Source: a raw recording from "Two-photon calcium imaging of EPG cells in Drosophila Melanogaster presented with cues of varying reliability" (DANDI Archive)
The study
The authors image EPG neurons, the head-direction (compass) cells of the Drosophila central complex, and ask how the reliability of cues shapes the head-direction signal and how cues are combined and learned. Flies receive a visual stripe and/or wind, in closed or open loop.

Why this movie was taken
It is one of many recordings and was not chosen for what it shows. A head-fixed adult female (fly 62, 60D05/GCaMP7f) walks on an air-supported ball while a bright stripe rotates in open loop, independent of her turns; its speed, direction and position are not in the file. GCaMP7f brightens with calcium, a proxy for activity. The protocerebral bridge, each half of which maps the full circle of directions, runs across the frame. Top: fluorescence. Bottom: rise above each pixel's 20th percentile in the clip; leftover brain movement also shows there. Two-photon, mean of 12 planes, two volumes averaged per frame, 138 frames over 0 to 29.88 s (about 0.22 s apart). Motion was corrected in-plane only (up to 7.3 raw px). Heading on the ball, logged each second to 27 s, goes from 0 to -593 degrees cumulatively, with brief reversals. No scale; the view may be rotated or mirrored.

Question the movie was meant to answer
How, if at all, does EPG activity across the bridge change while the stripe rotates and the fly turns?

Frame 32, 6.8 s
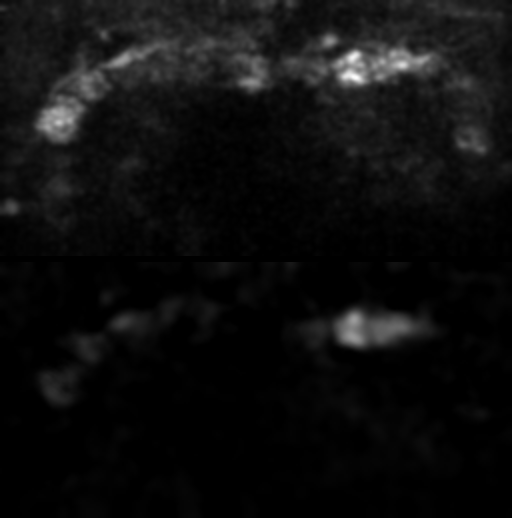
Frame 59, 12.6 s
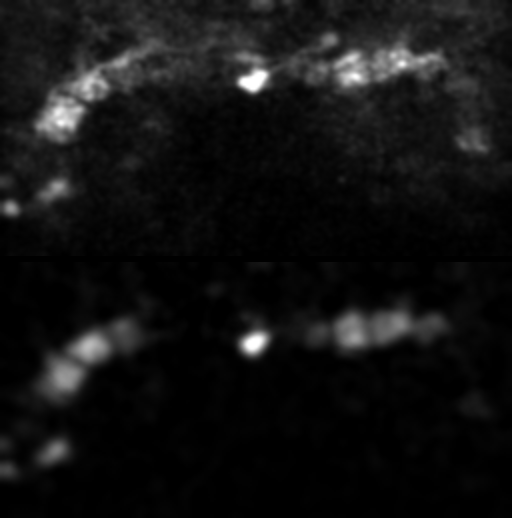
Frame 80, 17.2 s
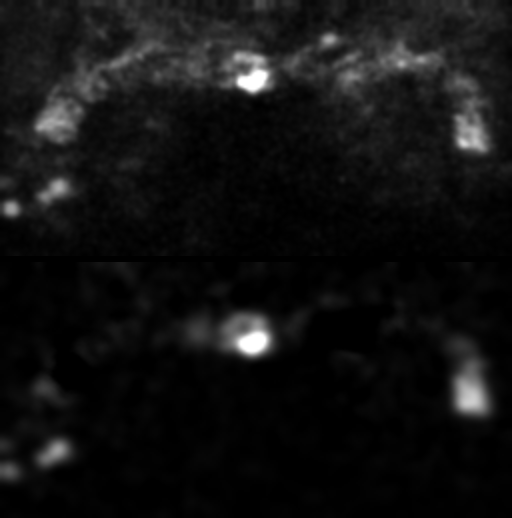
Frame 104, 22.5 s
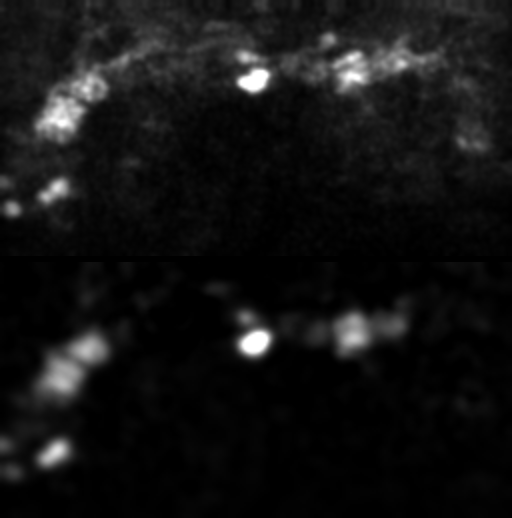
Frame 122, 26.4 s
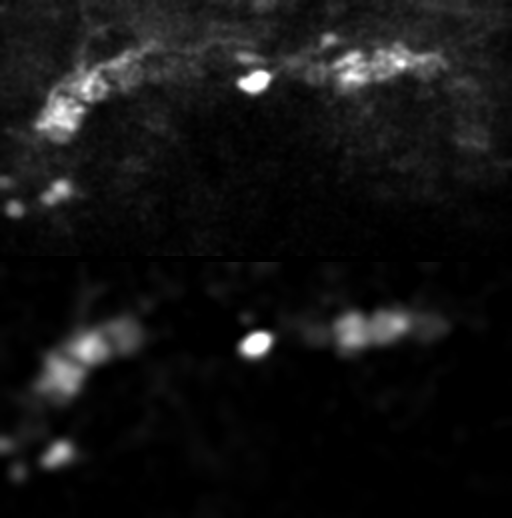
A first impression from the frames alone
A weak second focus keeps returning at a separate ring sector while the main bump stays lit. Extra activity accompanies the main sector at 5.9, 7.6, 11.8, 13.5, 21.2, 22.9 and faintly 27.3 s. At 5.9, 7.6 and 13.5 s the first half has a medial rise separated from its lateral peak, while the second half's lateral arm also rises. These are matched positions in the two maps, and most intervals lie near one beat or a multiple of it. Inference: stripe drive may sweep the whole ring each cycle as a weak wave that usually fails to capture the bump, so two headings briefly coexist. From other work, the ring is expected to hold one bump; slow GCaMP7f decay after a fast passage is the main alternative.

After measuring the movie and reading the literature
Second compass spot is mostly one moving patch
As a stripe swept around a fly about every two seconds, a second spot lit up in its compass once per sweep, but in most cases it is best read as the same patch of activity moving on quickly, and the tests here cannot show two headings lit at once.

First, what failed. The claim that two headings coexist needs overlap beyond what one fast bump gives. In a strict test, 8 of 138 frames of the main movie show two separated, driven foci. But simulated single bumps that follow a stripe and then snap across the rest of the ring give 7-49 such frames on average, and as many consecutive pairs as any movie. Coexistence is therefore not established. The deciding test, comparing the second focus with the stripe's logged position at full volume rate, cannot be run on this file.

The extra activity itself is real. The left medial sites and right lateral arm, matched positions in the two maps, brighten together (r about 0.9). Of 15 second-focus peaks, 13 fall at one phase of a 1.945 s beat. In-plane movement does not explain it. The beat equals 185 deg/s, close to the listed stripe speed of 180; that the stripe drives it is inferred.

The main bump does not simply stay lit. Averaged over 11 events with decay removed, main drive falls from 0.71 to 0.33 in two frames while the second focus peaks and fades, and the next sector climbs from 0.13 to 0.94. That is the order of one bump moving round the ring. In fly 68, at half the speed, the movement is visibly continuous. So at most of the listed times the second focus is best read as the bump in transit, and no failed-capture wave is needed.

Evidence the other way: main drive is still 0.55 in the second focus's peak frame, and stays above 0.6 for two frames at 5.9 and 27.3 s. At 19.0-19.4 s both foci rise together. In the same fly with a slower stripe, two foci last about half a second near 9.6 s and then converge between; 13.3 s looks similar. Random hopping does not easily give that movie's 7 consecutive pairs (maximum 5), though stripe-locked snapping does.

Across movies, strict hits were 12 (same fly), 6 (fly 66) and 3 (fly 68) of 138, and none in fly 30 at 31 deg/s or fly 34 in closed loop. Fast rotation therefore goes with the pattern, in three flies.

Processing could have helped produce it: frames average two volumes (0.217 s), GCaMP7f outlasts a fast passage, planes are averaged, and scaling uneven glomeruli can make false dips.

The nearest paper opened, PMC12321575, treats the bump as single in the passages read; its Extended Data Fig. 7 may show these data but was not viewable. What remains new is only the order of sites within a fast cycle.

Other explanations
1. True brief coexistence of an old bump and a visually driven second focus (first reader). For: 19.2-19.4 s here; same fly, slower stripe, 9.4-9.8 s with Lb 0.96-0.98 and Le 1.0-1.06, then convergence on Ld/Lc, and similarly at 13.3-14.2 s. The third run in that movie (14.4-14.8 s) was not shown to converge. Against: not required by the counts, a check. About 20%.
2. A single bump hopping randomly within frames. Hits match the main movie (0.15 s dwell: mean 5-13); consecutive pairs rarely reach the same-fly movie's 7 (40 runs per setting, max 5). Weaker than the stripe-locked version, whose pairs average 0.2-11 and reach 20.
3. Decay alone. Explains much of the overlap, but not both foci rising at 19.2 s unless the bump switches within frames.
4. One broad bump with an apparent dip from dim middle glomeruli; plausible at 5.9 s where Rd and Re also rise. Scaling each site by its 98th percentile can create false dips and peaks.
5. Brain motion. In-plane not supported; z-motion untestable in a mean of 12 planes, though matched sites in both halves argue against it.

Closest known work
Nearest opened: PMC12321575 (in part). Same: EPG bridge imaging, stripe, rotating open loop. It treats the bump as one, with position, width and amplitude, and says it sometimes does and sometimes does not follow a 120 deg cue shift. Left as new: only the frame-by-frame order of bridge sites within a fast stripe cycle.
PMC5440168 (passages opened): one bump per bridge half, in synchrony; cites cue jumps resetting the bump. Mostly darkness; no second focus within a half found.
PMC11365315 (passages opened): ring-attractor model switching from integration to winner-take-all under larger conflict. Model only.
PMC5955911, PMC9584540 (abstracts only): attractor theory with conflicting inputs or several bumps.
From memory, untested: Kim et al. 2017, optogenetic jumps of the bump; not opened. PMC8115876 and PMC4704792 could not be opened.

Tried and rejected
Decisive test, run after the first submission: the strict overlap test on simulated stripe-locked snapping single bumps (25 runs per setting). Mean hits 7-49, mean pairs 0.2-11, maximum 20 pairs, against 8 hits and 2 pairs in main and 12 and 7 in the same-fly movie. This came out against coexistence as a necessary reading. The simulation is not fitted to the data: it assumes equal noise and random sector gains, and may overproduce hits. 
One- versus two-bump fits flagged 72 raw and 55 decay-corrected frames, too lax because of uneven glomeruli. Winding from the population vector disagreed: left -0.4, right 2.5 turns. A looser two-peak counter was also matched by single-bump simulations. Cannot be run here: comparison with logged stripe position, full-rate volumes, z-motion. The bright midline bleb was left out of the site traces but lies within the ring profile of checks.

